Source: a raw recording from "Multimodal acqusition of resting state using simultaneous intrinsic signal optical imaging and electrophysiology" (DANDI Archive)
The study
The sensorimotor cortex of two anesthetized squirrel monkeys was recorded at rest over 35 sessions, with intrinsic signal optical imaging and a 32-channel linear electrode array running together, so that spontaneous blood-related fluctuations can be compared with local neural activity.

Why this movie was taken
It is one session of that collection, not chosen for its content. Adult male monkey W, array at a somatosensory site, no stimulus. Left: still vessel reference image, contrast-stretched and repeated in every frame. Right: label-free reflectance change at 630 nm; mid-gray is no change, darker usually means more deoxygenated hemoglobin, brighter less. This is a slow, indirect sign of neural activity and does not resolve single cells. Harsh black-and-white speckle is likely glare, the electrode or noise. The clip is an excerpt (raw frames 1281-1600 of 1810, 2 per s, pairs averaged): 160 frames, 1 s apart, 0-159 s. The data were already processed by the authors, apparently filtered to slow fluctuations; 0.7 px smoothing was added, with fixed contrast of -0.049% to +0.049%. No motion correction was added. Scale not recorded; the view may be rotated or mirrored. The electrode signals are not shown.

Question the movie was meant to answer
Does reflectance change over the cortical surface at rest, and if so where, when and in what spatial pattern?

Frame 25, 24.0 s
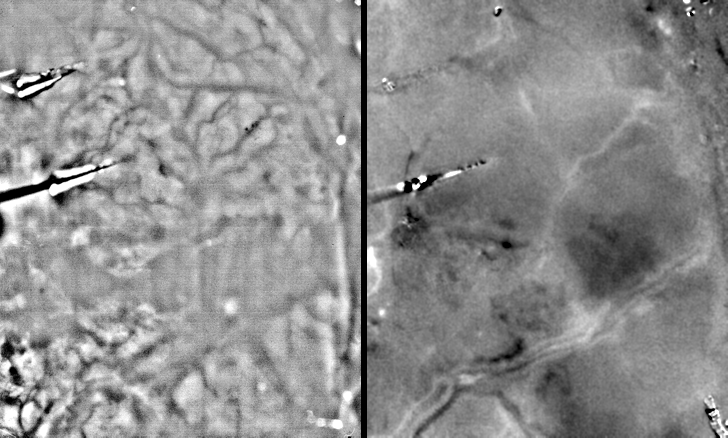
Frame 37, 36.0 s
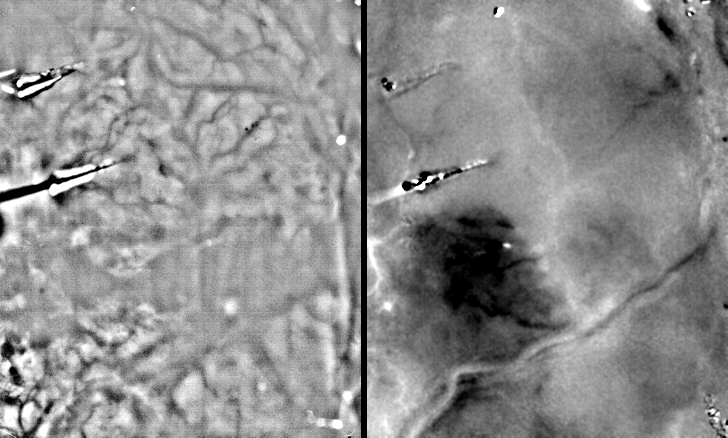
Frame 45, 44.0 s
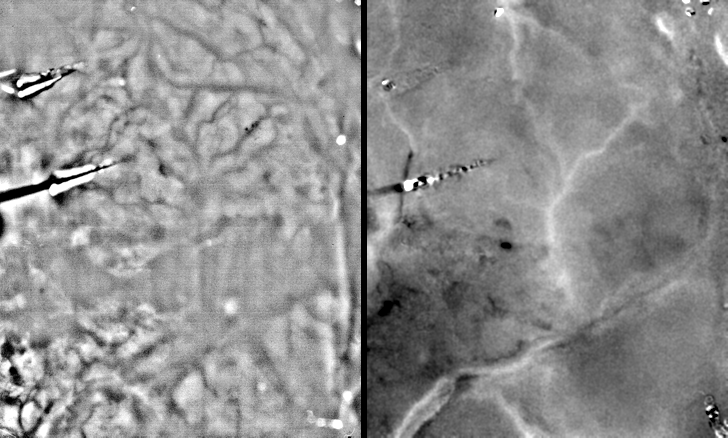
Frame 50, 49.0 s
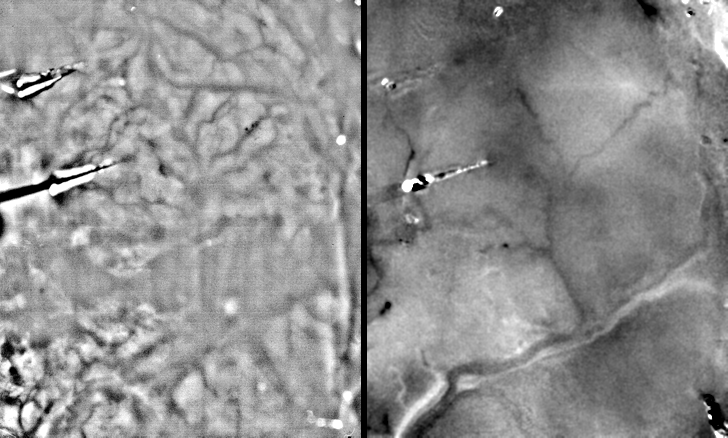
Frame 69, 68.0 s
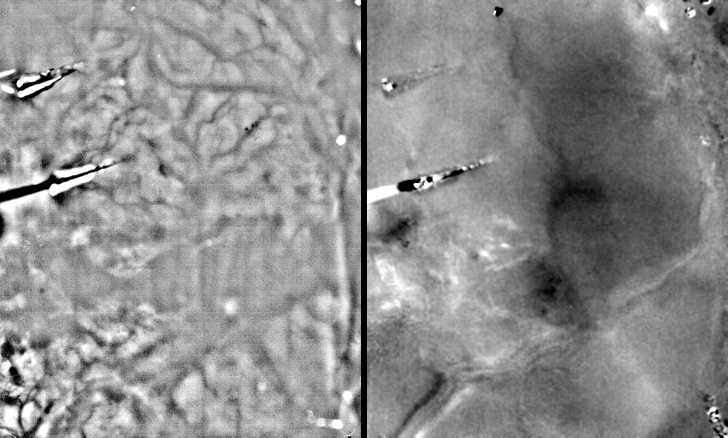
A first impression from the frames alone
Flanking tissue repeatedly takes on the limb's polarity a few seconds after the limb. Seen across cycles and not stated in the notes. Limb dark at 18 s, then crook dark at 22-24 s. Limb bright at 27 s, then a bright bed-side strip at 31 s. Limb dark at 49 s, then a dark bed margin at 54 s. Limb dark at 63 s, then a dark focus beside it and a dark crook at 68 s. Limb bright at 106-109 s, then a bright strip at 113-114 s after the limb has faded. Limb dark at 135 s, then a dark strip at 140 s. Limb bright at 145 s, then bright flanks at 149 s. Limb dark at 154 s, then a dark patch beside it and a dark crook by 159 s. A clear exception is 118-122 s, when the limb is dark but the bed-side strip stays bright. The notes call the tree and bed opposed at zero lag; this suggests a lagged, same-sign relation instead. Simple drainage predicts that tissue leads the vein, and arterial dilation with washout predicts opposite sign, so neither explains it directly. A volume wave passing from vessel to bed is one guess. Caveats: the pairs were picked by eye from frames about 4-5 s apart, and a band-limited oscillation produces quarter-cycle lags easily.

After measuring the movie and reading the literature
Tissue beside a vein lags on one side
In one resting-state movie of monkey cortex, tissue on one side of a probable surface vein tends to brighten and darken about three seconds after the vessel, but the other side is nearly in step, the delay changes with cycle length, and two other sessions do not show the same delayed strip.

The decisive tests could not be run: only 160 s of processed, single-wavelength data are available. Of those I could run, two went against the claim. The strip's lag alone is not significant against a zero-lag null (p 0.20 lower strip, 0.12 whole strip), and the delayed strip repeats in 0 of 2 sessions showing the apparent same vessel.

The first reader proposed that tissue on both sides of a curved vessel takes on its brightness seconds later. On the bed side this is partly seen. The same-sign bed extremum came later in 12 of 18 vessel extrema, simultaneously in 3, earlier in 1, with 2 missing. The effect sits in the lower strip: 3.5 s, bootstrap 2.6-5.2 s, and 2.5 and 4.3 s in the two halves. Peak height and lag together are unusual (p 0.020 and 0.004), uncorrected for choosing the strip afterwards. The upper strip has no clear lag. The crook is nearly in step, 0.5-1.0 s within 32 px; the 4-5 s gaps partly reflect still-frame spacing.

The lag is not a fixed delay: 10.0, 6.1 and 3.0 s in slow, middle and fast bands. The first reader listed such scaling as a refutation. One band moves from vessel to bed, but others move inward or stay put.

Tissue on the left generally leads the vessel and tissue on the right is level or late in 3 of 3 sessions, though not in one half of one session, nor immediately left of the vessel in this movie. The mean of all surrounding tissue stays within about 0.7 s of the vessel in 3 of 3 sessions. The vessel looks like a collecting vein in the reference images (inference). I favour a smooth phase difference across tissue, pooled by the vein. This is inferred, not tested, and does not explain the lower strip; the junction with the large vessel predicts that strip better than the limb. In this movie pooled tissue is slightly late, against simple drainage.

Processing could contribute. Each movie's frame mean is nearly constant and at least 97% of power lies below 0.1 Hz, consistent with global-signal removal, which can create opposed signals (PMC4923135). The strip lag survived 8 of 8 re-referencings, but the removed signal cannot be restored. Pair averaging (1 s) is too short to produce a 3 s lag; excerpting leaves few cycles and could produce it by chance.

The nearest paper opened, PMC6099526, already reports seconds-long phase gradients in cortical blood signals. What remains new is one one-sided strip in one monkey, one vessel, one movie.

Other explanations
1. Wave of volume or oxygenation from vessel into bed (first reader). For: lag rises with distance, 1.7 to 3.5 s by 32 px; one oblique band from limb to deep bed at 108-130 s. Against: another band runs towards the limb (33-40 s), others stay confined, delay scales with period, no lag in the upper strip, 0 of 2 repeats. About 10%.
2. Chance and narrow band: the 'lag' is an independent slow local signal added to zero-lag shared signal. For: lag-only p 0.20 and 0.12; 160 s; post hoc strip. Against: joint p 0.020 and 0.004, same direction in both halves. About 17%.
3. Processing (near-zero frame mean, band limit). For: see full report. Against: strip lag stays positive, 2.4-3.6 s, in 8 of 8 re-referencings by adding or subtracting another region's mean. This does not restore the removed global signal. As sole cause, about 8%.
4. Junction with the large vessel or a separate feeder drives the strip. For: the junction leads the strip by 1.5 s, r 0.70, stronger than the limb (r 0.57). Not tested further. About 10%.
5. Zero-lag blur of limb plus opposed deep bed. Against: predicts 0.1 s, R2 0.06. Blur still inflates innermost bands. About 5%.

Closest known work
Nearest: PMC6099526 (opened at passages). Slow hemoglobin oscillations in exposed human cortex with continuous phase variation inside a region, a few seconds and sometimes 15 s, read as a possible local wave. Same: seconds-long smooth phase shifts in label-free cortical imaging. Differs: human, near 0.1 Hz, oxy/deoxy separated, not organised around one vein. Left as new: only the one-sided, roughly quarter-cycle strip beside one vessel, in one movie.
PMC12715225 (opened at passages): anaesthetised rat, vasomotion as a travelling wave along surface arteries; deoxyhemoglobin follows draining veins more closely. Differs: arterial, total hemoglobin, faster.
PMC10406257 (opened at passages): awake squirrel-monkey fMRI lag maps resembling blood circulation; whole brain, coarse.
PMC4923135 (opened at passages): draining veins late in human fMRI lag maps; static global-signal regression introduces false negative correlations.
PMC6756514 (opened at passages): human fMRI lag structure is deoxyhemoglobin dependent, venous sinuses downstream.
PMC12159494 (search abstract only): haemodynamic travelling waves in inflamed rat cortex.

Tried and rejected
A fixed delay (10, 6.1, 3.0 s by band). Zero-lag mixing of limb and deep bed (predicts about 0.1 s). A general rule that flanks follow the limb (left tissue leads in other sessions). Phase-randomised surrogates of the limb gave low p values for near bands, but zero-lag correlation drives those; the zero-lag null of a check replaces them and is much less favourable. The correlation-selected territory mean was circular; the geometric one replaces it. Other vessel segments show their own side-dependent lags (-0.7 to +3.2 s in the main movie), so the limb is not special. In rec_16217866 the lower right flank peaks at 5.7 s (r 0.43), an isolated value I did not interpret. Repeated frames: none; saturation 1%. Cannot be run here: full 1810-frame recordings, unfiltered data with the global signal, a second wavelength, electrode signals.

